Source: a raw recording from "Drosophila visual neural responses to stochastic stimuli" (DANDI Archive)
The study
The authors alter ion channel expression in single neuron types of the motion-detection circuit in the Drosophila optic lobe, to ask how the timing of excitatory and inhibitory inputs to direction-selective T4 (light edge) and T5 (dark edge) cells relates to the speed tuning of motion detection.

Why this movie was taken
The collection records visual responses of individual cell types in control and manipulated flies. Here, in a living female fly, Mi1 neurons (excitatory medulla inputs to T4) carry RNAi against the sodium channel para. Two-photon imaging (930 nm excitation) of GCaMP6f, brighter when calcium rises; one greyscale panel. The clip covers 0 to 59.69 s, an excerpt (raw frames 7241-8020 of 11577), 4 raw frames averaged per frame, about 0.31 s apart, assuming the file's 13 Hz rate (its series header says 3 Hz, taken to be an error). Averaging hides faster changes. Visual stimuli were used in the session, but what was shown during this clip is not stored. Horizontal stripes or uniform flicker are probably stray stimulus light; black margins and jumps may come from prior motion correction. Light smoothing, fixed contrast; bleaching not corrected. Scale and orientation unknown; no structures are labelled.

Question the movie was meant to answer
How does calcium in Mi1 neurons with para RNAi vary over time and between places during a visual stimulation session?

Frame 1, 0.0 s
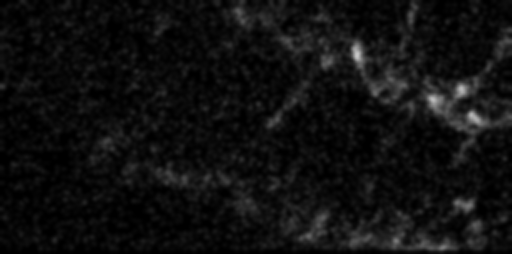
The Mi1 neurons appear mostly at low calcium, with GCaMP6f dim along their arbors and bright only in a few compact spots. Mi1 is a columnar cell, roughly one per point in visual space. From other work, its axon crosses the medulla and branches mainly in layers M1, M5 and M9–10. Light increments reduce glutamate release from L1, whose glutamate is inhibitory, and Mi1 calcium rises. L1 is not the only source of this ON response: GABAergic inhibition contributes, and Mi1 keeps responding without its own GluClα receptor (PMC6845231). Mi1 then releases acetylcholine onto T4 dendrites in M10.

The two sloping bands of tangled processes here are probably two such layers, and the thin oblique neurites between them probably segments of Mi1 axons passing through the optical plane. Which band is distal cannot be told. The brightest swellings lie in the upper band and could be varicosities with higher calcium, but denser membrane, more indicator or better focus would look the same in one frame.

Para carries the fast voltage-gated sodium current. Mi1 signals are thought to be largely graded, so knocking para down should not silence them, but may make responses smaller or slower and shift the timing of excitation onto T4. GCaMP6f and the averaging will blur such shifts; what can be followed is whether calcium rises, where, and whether neighbouring columns change together.

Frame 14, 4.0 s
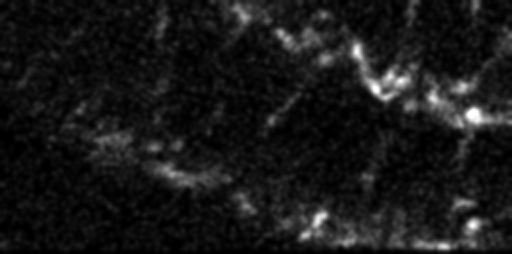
Mi1 calcium rises by 0.6 s and more strongly by 4.0 s, with smaller swings between. At 0.6 s both layers brighten, and the upper-layer arbors reach a low near 3.1 s. One compact terminal in the lower band behaves differently. Faint at the start, it brightens about fourfold by 0.6 s and still holds more than twice its starting level through the upper layer's low, so its column probably receives more sustained drive.

The second rise is uneven. Between 3.4 and 4.0 s a U-shaped arbor in the upper band brightens about fourfold and one varicosity nearby about two and a half-fold, while two varicosities between them gain much less. That suits columnar cells seeing different points in space, each depolarizing as its own inhibition is relieved. If so, para-depleted Mi1 still produces sizeable calcium signals, as expected for a largely graded neuron.

The faint background, probably stray stimulus light, brightens by 3.7 s, just before this rise. That fits a response to a light increment, although one coincidence cannot establish it. Focus is a real alternative: thin neurites also become clearer at 4.0 s, so a small axial shift could contribute.

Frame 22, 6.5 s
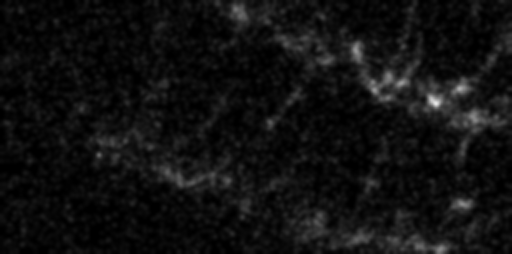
Mi1 calcium falls from the 4.0 s peak, then the U-shaped arbor surges again to a still higher peak at 5.8 s. The arbor drops sharply by 4.3 s and is low by 4.9 s, while the brightest varicosity beside it fades more gradually. Between 5.2 and 5.8 s the arbor brightens about threefold, with the swelling at its upper end, whereas the nearby varicosities gain a third or so. By 6.5 s the arbor is nearly back to its low. This column probably receives a brief input that its neighbours share only partly.

In the lower layer, the compact terminal that had stayed bright falls to about a quarter between 4.9 and 5.5 s and remains faint, while its close neighbour persists. It does not join the 5.8 s surge, so a uniform change in excitation or focus cannot explain both. Thin neurites also clear at 5.8 s; a small focus change or calcium entering these neurites themselves could do this.

As the surge ends, Mi1 probably repolarizes under returning inhibition, closing calcium channels while pumps and buffers clear calcium. GCaMP6f unbinding also shapes the decay, so without a control its speed cannot reveal a para effect.

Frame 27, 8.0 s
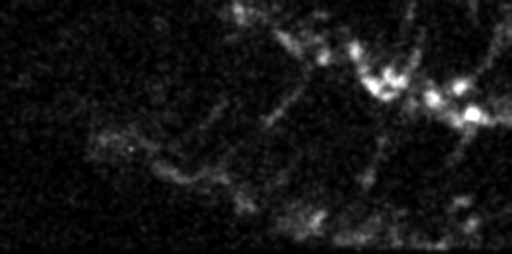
Mi1 calcium rises sharply and almost together across several upper-band varicosities at 8.0 s, after a mostly quiet stretch. The U-shaped arbor first rises briefly on its own at 7.1 s and fades by 7.7 s while its neighbours barely change. One averaged frame later, the arbor, both adjacent varicosities and a third just beyond them all brighten, the third most strongly.

This rise is more synchronous than the one at 4.0 s, so these columns probably received a shared input, such as a light increment covering several points in space. The oblique neurite away from them hardly changes, which argues against a uniform excitation increase, though local movement or focus could still contribute.

The lower layer brightens much less, apart from one small terminal. Its arbors may belong to other columns, or calcium entry may differ between Mi1 compartments. The rise within about 0.3 s shows that fast calcium entry persists under para RNAi, but not whether it is slower than in controls.

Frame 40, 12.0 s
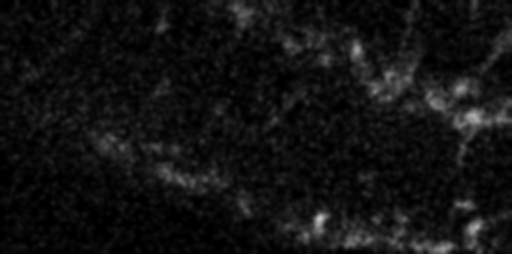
Mi1 calcium in the upper layer now rises and falls repeatedly, with several neighbouring varicosities changing together. The U-shaped arbor and the varicosities beside it dim by 8.6 s, brighten at 9.2 s, fall by 9.8 s, are high again at 10.8 s and fade through 11.4 to 12.0 s. Shared input, such as brightening over several points in visual space, could depolarize these columns together, with calcium clearing as inhibition returns.

The lower layer follows differently. One compact terminal, mostly faint since about 5.5 s, switches on between 9.8 and 10.5 s, gaining about eightfold, then settles but stays well above its earlier level. Other lower terminals and arbors rise with it. At 12.0 s this layer is still raised although the upper layer is low. Its quiet spell was therefore not an inability to respond; its columns may have entered a period of stronger input, though a local focus change remains possible.

The thin neurite leaving the third varicosity rises and falls in proportion with it, nearly doubling by 9.2 s. Calcium may spread along this probable axon, or both may shift in focus together, so the neurite is not an independent focus marker. Para-depleted Mi1 thus shows repeated large calcium swings.

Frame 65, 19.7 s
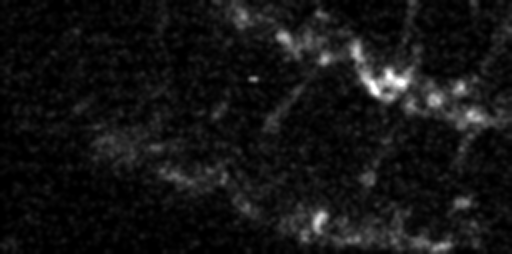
The Mi1 neurons exchange activity between layers near 15.1 s, much as they did near 5.2 s. From 12.0 s to about 15 s the U-shaped arbor is mostly dim, although the swelling at its upper end is bright, while the lower-layer arbors strengthen. The compact lower terminal stays bright for about five seconds after 10.2 s, then fades by 15.4 s. By 16.0 s the arbor is intense and much of the lower layer has weakened.

The background, probably stray stimulus light, fluctuates strongly before this exchange and is nearly steady after it. A change of stimulus block could therefore have shifted the balance of drive between Mi1 columns. The tissue keeps its outline with little sideways displacement, which fits calcium better than a simple shift in position, although a stimulus-locked axial or tilting movement is not excluded.

Afterwards, the upper layer swings again. The arbor dims by 17.2 s, peaks at 17.8 s together with the third varicosity, which more than doubles, falls by 19.1 s and peaks once more at 19.7 s, when that varicosity stays modest. Neighbouring columns thus probably share some inputs and not others, with inhibition lifting and returning over a second or less.

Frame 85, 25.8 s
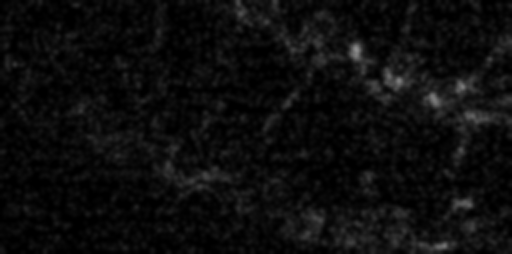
Mi1 activity swaps layers again: the U-shaped arbor loses about half its signal by 20.3 s, and the deeper of two compact lower terminals, almost invisible at 19.7 s, turns on by 20.6 s. It stays bright through 24.9 s and is gone by 25.5 s, once more about five seconds. Stray light fluctuates more strongly again during this period, so the alternation probably follows blocks of the visual stimulus. What differs between blocks is unknown.

Within the block, the arbor stays mostly low and partly recovers at 23.7 to 24.0 s, when the varicosities and lower terminals also brighten. The third varicosity remains bright throughout, even while the arbor is low, so its column probably receives different drive. The oblique neurite weakens and returns, which could be focus or calcium within it.

The drop at 25.8 s spans both layers. The lower terminal had already switched off, so its loss belongs to the block change rather than to this drop. The remaining fall could include shared inhibition closing calcium channels, but the third varicosity becomes a streak and the lower arbors change outline, so tissue movement probably contributes. It is weak evidence for synchronous repolarization.

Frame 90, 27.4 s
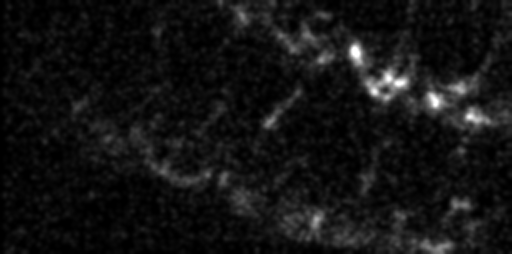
Mi1 calcium stays low for about a second, then jumps together in a cluster of neighbouring upper-layer columns. The U-shaped arbor and nearby varicosities remain dim through 26.8 s even though the oblique neurite and lower arbors are clear again by 26.2 to 26.5 s. Movement alone should have reversed as the tissue came back into view, so part of the preceding fall was probably real calcium loss.

The arbor begins to rise at 27.1 s, and by 27.4 s it, the swelling at its upper end, the nearest adjacent varicosity and the third one all roughly double, while the other adjacent varicosity gains less. The oblique neurite does not change and the arbors beyond the swelling gain little. Such a local, shared rise suits input reaching adjacent points in visual space, perhaps brightening that relieves inhibition.

The lower layer takes a smaller and uneven part: some compact terminals gain about a third while the thin arbors weaken slightly, and the deeper terminal stays off. A small focus shift probably adds to the picture, since the neurite below the third varicosity breaks up while another between the layers appears.

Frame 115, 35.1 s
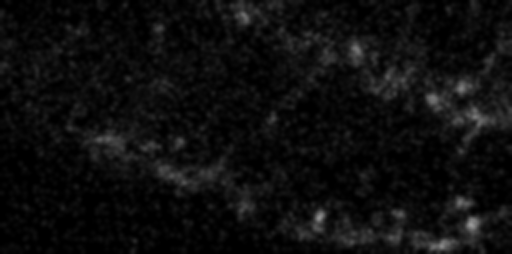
Calcium in the U-shaped arbor's column stays raised for over three seconds, with dips, and then falls as the lower layer takes over. The arbor peaks at 28.3 s, sags to about half by 29.5 s and peaks again at 30.2 s. The adjacent and third varicosities, modest through the first peak, join the second strongly, so these columns probably receive partly shared, partly separate drive. All fall by 31.1 s, probably as returning inhibition closes calcium channels.

The deeper lower terminal, faint since about 25.5 s, brightens more than twofold between 30.2 and 30.5 s and remains bright through 35.1 s. This repeats the switches near 10.2 and 20.6 s, so the Mi1 population follows an alternation of about ten seconds, half with the lower layer raised and half with the arbor raised. Stray light again fluctuates more after 30.5 s, which suits stimulus blocks.

Within the new block the layers change together more than before: the arbor, varicosities and lower terminals share a brief peak at 32.3 s, and the varicosities and lower arbors another at 34.2 s. By 35.1 s the upper layer is low. The oblique neurite weakens through this block, and axial movement remains possible.

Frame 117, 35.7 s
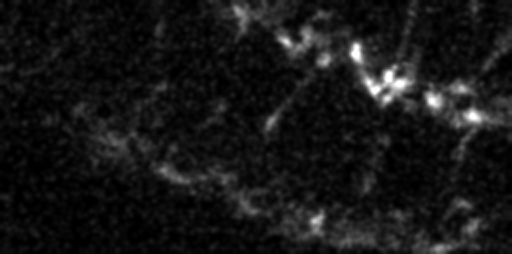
Mi1 calcium rises again across the upper layer, and this time the rise reaches more columns than the one at 27.4 s. By 35.4 s the nearest adjacent and third varicosities are already brighter, while the U-shaped arbor has only begun to rise. By 35.7 s that arbor and the swelling at its upper end are intense, and the arbors beyond the swelling have joined in. This staggered onset would suit a brightening that reaches neighbouring columns at slightly different times, each depolarizing as inhibition lifts, but two averaged frames cannot establish a direction of travel.

The oblique neurite gains only a little by 35.4 s and most of its signal by 35.7 s, together with the arbor and with the arbors beyond the swelling, from which it seems to leave. Calcium could therefore be rising in this probable axon along with its own cell, but a return to focus would look the same. The arbor's roughly fivefold gain from 35.1 to 35.7 s exceeds the neurite's, so calcium entry probably contributes to the arbor's step.

The lower layer joins weakly: one terminal and the thin arbors brighten, while the deeper terminal below the third varicosity fades slightly. Tilt or different column input could explain this difference.

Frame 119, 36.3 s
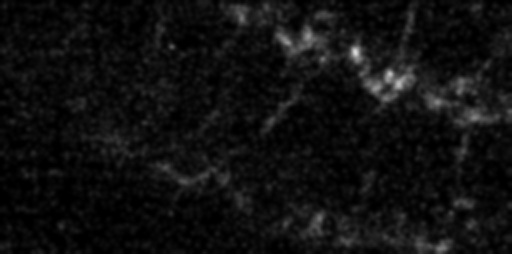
Mi1 calcium falls across the upper layer within about 0.6 s of its peak, but not in every column at once. By 36.0 s the third varicosity has lost about a third of its signal, while the U-shaped arbor, its end swelling, the nearest adjacent varicosity and the arbors beyond the swelling stay bright, though display saturation could hide an early decline. By 36.3 s these dim too, most strikingly the adjacent varicosity. The third varicosity, already raised at 35.4 s, thus starts to fall before the arbor, which suits neighbouring columns driven with a short offset.

Returning inhibition probably closes calcium channels while buffers and pumps clear calcium. The oblique neurite also loses over a third of its signal by 36.3 s, and the process above the arbor fades after 36.0 s, so they do not rule out a focus change; the larger fall in the varicosities still favours some calcium loss.

The lower layer dims more abruptly. Its deeper terminal more than halves by 36.0 s and stays faint, about five and a half seconds after it switched on. This ends another lower-layer period, and the stray light is steadier afterwards, so the stimulus block has probably changed.

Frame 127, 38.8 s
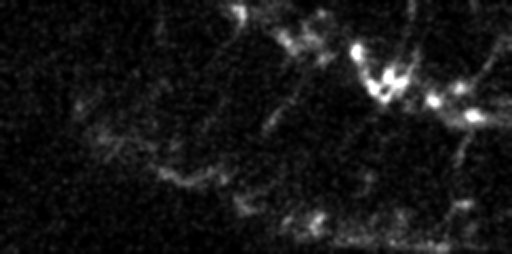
Mi1 calcium bottoms out, rises weakly, then jumps across the upper layer. The U-shaped arbor and its neighbours are lowest near 36.6 s. They recover together to a modest peak at 37.5 s, after which the arbor dims at 37.8 s while the adjacent varicosities hold more of their signal. The arbor's end swelling begins to climb by 38.2 s. Between 38.5 and 38.8 s the arbor nearly doubles, and all the nearby varicosities and the arbors beyond the swelling gain about 70 percent. The rise therefore reaches the whole visible upper cluster in similar proportion, though those farther arbors remain dimmer.

A shared input, perhaps a light increment lifting inhibition over several columns, could open calcium channels this synchronously. The oblique neurite gains only about a quarter between 38.5 and 38.8 s, so calcium entry probably dominates, although sharper outlines suggest steadier tissue adds some contrast.

The third varicosity does not clearly lead the arbor this time, which weakens the idea of a consistent offset between columns. The lower layer brightens only slightly and its deeper terminal stays off. Large responses thus still recur under para RNAi.

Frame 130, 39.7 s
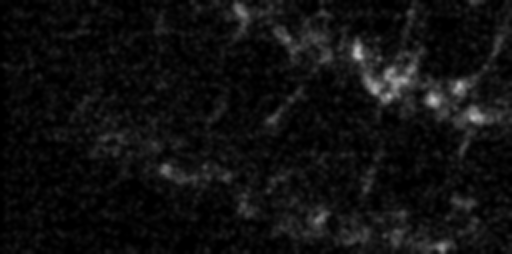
Mi1 calcium falls across the upper layer over about 0.9 s, fairly synchronously but in uneven steps. By 39.1 s the nearest adjacent varicosity and the arbor's end swelling have already dimmed, while the U-shaped arbor stays intense. The arbor and third varicosity decline at 39.4 s, and the arbor drops most steeply by 39.7 s. Saturation could hide an earlier decline in the arbor, so its apparent lag is weak evidence for a separate time course.

The oblique neurite holds its signal through 39.4 s as the terminals fade, so calcium clearance probably dominates: returning inhibition would close calcium channels while pumps and buffers remove what entered. GCaMP6f unbinding also slows the visible decay. Focus may exaggerate the last step, since the oblique neurite then dims too and the arbor's outline breaks up as a thin process between the layers becomes clearer.

The lower layer did not share the surge, but it does share the fall. Its brightest compact terminal loses about half its signal by 39.7 s and the band around it a third, while the deeper terminal below the third varicosity remains off.

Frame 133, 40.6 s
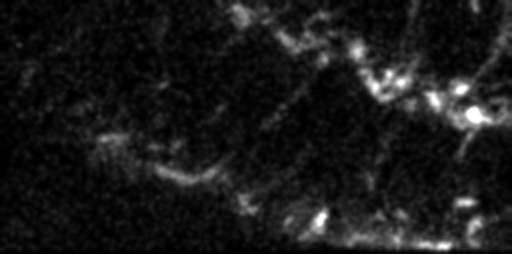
Mi1 calcium rises again, and this time both layers take part. The adjacent and third varicosities brighten sharply by 40.3 s, while the U-shaped arbor stays modest until 40.6 s, when the third varicosity is the most intense structure. This order resembles the staggered onset near 35.4 s, so separately driven columns remain plausible after the near-simultaneous rise at 38.8 s.

The lower layer strengthens from 40.0 s, and its deeper terminal, faint since 36.0 s, rises almost threefold by 40.3 s and further by 40.6 s. It last switched on near 30.5 s, so the alternation of about ten seconds continues, and the stray light begins to fluctuate again, brightening at 40.6 s. A new stimulus block probably raises the lower layer's drive. Steadier focus could add to the sharper outline of its long arbor, but the oblique neurite does not brighten, so more excitation light alone cannot explain the rise.

The neurite leaving the third varicosity points toward the lower terminals and brightens too, so they may belong to one Mi1 axon depolarizing as inhibition lifts. The connection is not traced, and other lower arbors rise as well.

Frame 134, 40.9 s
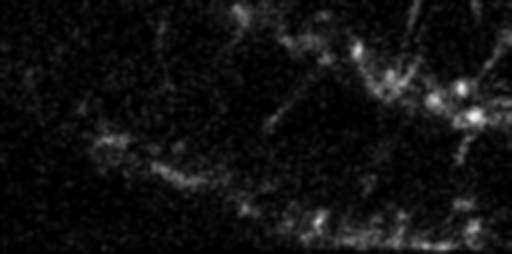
Mi1 calcium drops across the upper layer within one averaged frame, ending a rise that lasted well under a second in the U-shaped arbor. That arbor loses the most signal and the adjacent varicosity fades clearly. The third varicosity shrinks but remains among the brightest, although saturation at 40.6 s could hide how far it fell. It does not lead the decline as it did near 36.0 s, so a fixed order between columns again looks unlikely.

The oblique neurite and the one beneath the third varicosity stay visible, so calcium clearance probably contributes, with L1 inhibition returning and channels closing. A drop this fast may approach the indicator's own decay, so it says little about para. Focus also shifts: a process above the arbor sharpens as the arbor's outline changes, while its end swelling barely dims.

The compact lower terminal fades along with the third varicosity, as one shared axon would predict, but other lower arbors dim too, so the support is weak.

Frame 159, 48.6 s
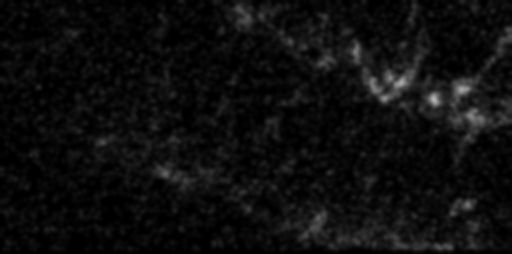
Mi1 calcium first remains higher in the lower layer, then shifts to the U-shaped arbor. The arbor is near its floor from 41.5 to 44.0 s. At 42.2 s thin neurites are also faint, suggesting some movement, but the low outlasts it: at 43.1 s the third varicosity, the end swelling and the lower terminals brighten strongly while the arbor gains little. Its column therefore probably lacks drive that others receive.

The arbor climbs to a peak at 44.9 to 45.2 s together with the varicosities and the oblique neurite. By 45.5 s the lower layer drops within one averaged frame, its deeper terminal losing over half, about five seconds after it rose. This matches the earlier exchanges near 5.2, 15.1, 25.2 and 36.0 s, and stray light again becomes steadier, so a stimulus-block change is a better explanation than a chance tilt, although stimulus-locked movement is not excluded.

The arbor then surges to its highest value of this interval at 46.8 s and stays high, with a brief dip, until 48.0 s before falling by more than half at 48.6 s. Changing inhibition could drive these swings. The third varicosity follows the later steps, while the varicosity beside the arbor changes less. The oblique neurite stays dim throughout, so the arbor's surge does not need better focus.

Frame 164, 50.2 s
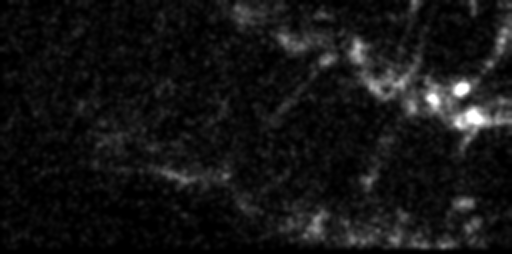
Mi1 calcium probably rises in the columns beside the U-shaped arbor and stays high, while the arbor's own column does not follow. The varicosity nearest the arbor and the third varicosity jump within one averaged frame, by 48.9 s. The nearest one then roughly levels off, whereas the third and the other adjacent varicosity keep gaining through 50.2 s, although saturation hides their true peaks. The arbor stays modest and is diffuse at 49.8 s. Separate input to each column could cause this split, with sustained relief from L1 inhibition holding calcium channels open in the varicosities. This rise lasts over a second, unlike the brief ones near 38.8 and 40.6 s.

Focus also contributes: the oblique neurite, another between the layers and the long lower-layer arbor emerge or sharpen by 50.2 s. The first jump precedes most of this sharpening and is the better evidence for calcium entry. Below the third varicosity, the deeper of two compact terminals brightens at 48.9 s but fades as that varicosity strengthens, so a shared axon remains unsupported.

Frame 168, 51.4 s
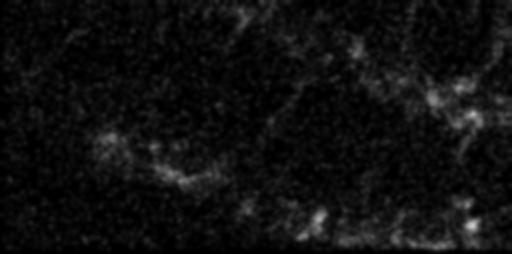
Mi1 calcium drains from the upper-layer varicosities over about 1.2 s, ending the sustained rise. All three varicosities begin to fall at 50.5 s, the farther adjacent one most clearly, although saturation could hide part of the change in the others. They decline steadily to about 40 percent or less of their 50.2 s level by 51.4 s. This fall is slower than the one-frame drop at 40.9 s, so GCaMP6f decay alone need not set its pace; inhibition may be returning gradually, leaving some calcium entry as pumps and buffers work. The neurite beneath the third varicosity loses nearly half its signal too, so it does not separate calcium loss from focus.

As the upper layer falls, the lower layer rises. From 50.5 s the long arbor and several terminals strengthen, and the deeper terminal below the third varicosity about doubles by 50.8 s and stays bright. This again falls about ten seconds after the previous lower-layer onset, and the stray light fluctuates more, so a new stimulus block probably shifts drive toward these columns. The opposite changes of the deeper terminal and the third varicosity offer no support for a shared axon.

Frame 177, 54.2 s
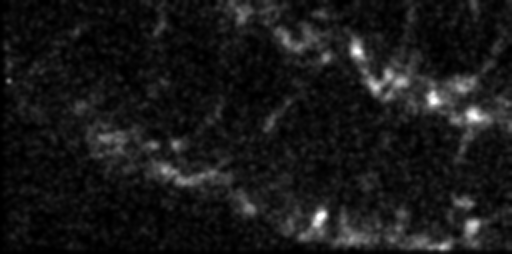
Mi1 calcium rises by 51.7 and again by 54.2 s, with a slower, uneven fall between. At 51.7 s the U-shaped arbor, both adjacent varicosities and the third brighten within one averaged frame. The oblique neurite also gains slightly, so focus may contribute. The arbor is dim again by 52.6 s, but the varicosities fade more gradually, and the third briefly brightens again at 52.6 s without the arbor. Returning inhibition may therefore close calcium channels sooner in the arbor's column.

At 53.5 s terminals and thin neurites are all faint, so movement probably deepens that low point. By 54.2 s the arbor's end swelling, the nearest and third varicosities are bright, while the arbor itself is only moderate and the farther adjacent varicosity rises less. The stray light has brightened from its low at 53.2 to 53.5 s, so this rise could be a response to light, though sharper outlines suggest refocusing adds to it.

The lower layer joins both rises, especially one compact terminal. The deeper terminal below the third varicosity stays raised throughout, as it has since 50.5 s, so its brightening with the varicosity at 54.2 s adds little support for a shared axon.

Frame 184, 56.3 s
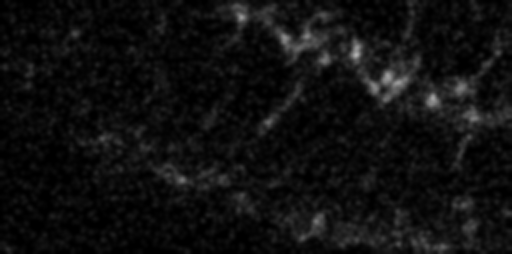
Mi1 calcium falls, rises once more and then drains from the upper layer, while the lower layer switches off. The low point at 54.8 s is uncertain, because terminals and the oblique neurite weaken and blur together, suggesting movement. By 55.4 s the third varicosity, the nearest one and the arbor's end swelling are bright again, while the U-shaped arbor strengthens mainly by 55.7 s. The third varicosity then dims clearly by 56.0 s and the arbor more by 56.3 s. This offset recalls 35.4–36.3 s, so neighbouring columns may sometimes be driven in sequence, though not consistently.

The final fall is better evidence of calcium clearance: the oblique neurite and the one beneath the third varicosity stay visible as the terminals fade, as expected if returning inhibition closes calcium channels.

The lower layer is bright through 55.4 s and drops at 55.7 s, its deeper terminal losing more than half in one averaged frame, about five seconds after it rose. Stray light becomes steadier at the same time. The regularity of these exchanges favours a stimulus-block change, with the arbors beyond the swelling gaining as the lower layer fades; stimulus-locked tilt remains possible.

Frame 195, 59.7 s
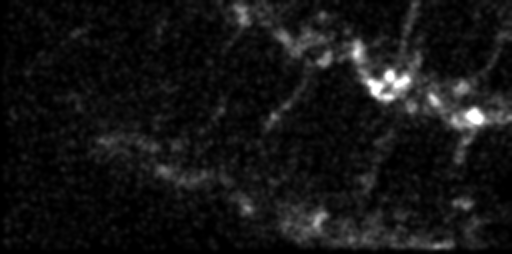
Mi1 calcium rises twice in the U-shaped arbor and the third varicosity, near 57.8 and 59.7 s, while the two adjacent varicosities stay modest. The third varicosity brightens first, at 57.5 s, and the arbor, its end swelling and the arbors beyond it join by 57.8 s. All weaken by 58.5 s. The order then reverses: the arbor strengthens at 59.1 s while the third varicosity stays level, before both become intense at 59.7 s. Columns probably receive partly separate drive as inhibition lifts, with no fixed sequence between them.

The neurite beneath the third varicosity brightens and thickens with it at 57.8 s and again by 59.7 s, and the oblique neurite also gains strongly at 57.8 s and brightens again by 59.4 s. Calcium may rise in these probable axons along with their terminals, although better focus would look similar. Focus contributes at 59.7 s, when processes above and below the arbor emerge. The lower layer shows no comparable surge, and its deeper terminal stays off from 55.7 s to the end, as in the earlier arbor-dominated periods.

Para-depleted Mi1 therefore still produces large calcium rises at the end of the clip, but without controls or known stimulus content, their size and speed cannot reveal what para loss changed.

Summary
Mi1 neurons relay light increments to T4. In other work, reduced glutamate release from L1, together with GABAergic circuits, lets Mi1 calcium rise (PMC6845231), and acetylcholine is released. Here, para-depleted Mi1 showed calcium change on two time scales. Slowly, activity alternated with a period of about ten seconds. The lower layer, most clearly one compact terminal, was raised for about five seconds from near 0.3, 10.2, 20.6, 30.5, 40.3 and 50.5 s and low between; the upper U-shaped arbor did roughly the opposite, while nearby varicosities had no consistent preference. Faster rises lasting a second or so rode on this, including 4.0, 5.8, 8.0, 9.2, 27.4, 35.7, 38.8, 40.6, 46.8 and 57.8 s, and a longer one in the varicosities at 48.9–50.2 s. Neighbouring columns probably shared some drive and received some separately. Returning inhibition and calcium clearance probably ended each rise. Movement or focus altered some signals, especially around 25.8 and 53.5 s.

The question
The movie answers this partly. Calcium in Mi1 varies over fractions of a second to a few seconds and also in a regular cycle of about ten seconds, with no lasting decline. In place, the compact lower terminal is about three times brighter, and other lower structures roughly 1.3 to 1.7 times, in one half-cycle, when the arbor averages about 0.6 of its level in the other. Stray light fluctuates about three times more in that same half-cycle, so the cycle probably follows stimulus blocks. Within those blocks calcium in both layers tends to rise about 0.3 s after the stray light brightens, as expected of an ON cell. The link is moderate and rests on the background being stimulus light. The tissue shifts very little sideways between half-cycles, and the arbor keeps the shape it has when dim in the other half, but stimulus-locked axial movement is not excluded. Averaging and saturation limit measurement, and a para effect cannot be established without matched controls and known stimuli.

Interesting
First, the two layers change in opposite directions every five seconds. A stimulus alternating between strong and weak fluctuation could raise some columns and lower others, by adaptation or surround inhibition. Confidence is high in the cycle, moderate in its visual origin and low in the mechanism. A roughly ten-second cycle also appears in other recordings of the collection, including a control, where most cells instead fall in the fluctuating half. Logged stimuli with a calcium-insensitive reference fluorophore would test it.

Second, fast changes in the two layers are more closely linked in the fluctuating half-cycle than in the steady one, when upper-layer surges often lack a lower counterpart (27.4, 38.8 s). Shared full-field light could couple them in one half and local input separate them in the other, or the layers may simply sample different cells. Confidence is moderate to low. Labelling single Mi1 cells and imaging both layers would decide.

Third, thin neurites often rise and fall with the terminals they seem to join, as below the third varicosity. They may carry calcium themselves, so they are poor focus markers. Confidence is moderate; the best cases of a terminal falling while neurites held are 39.1–39.4 and 56.3 s. The reference fluorophore would separate the two.

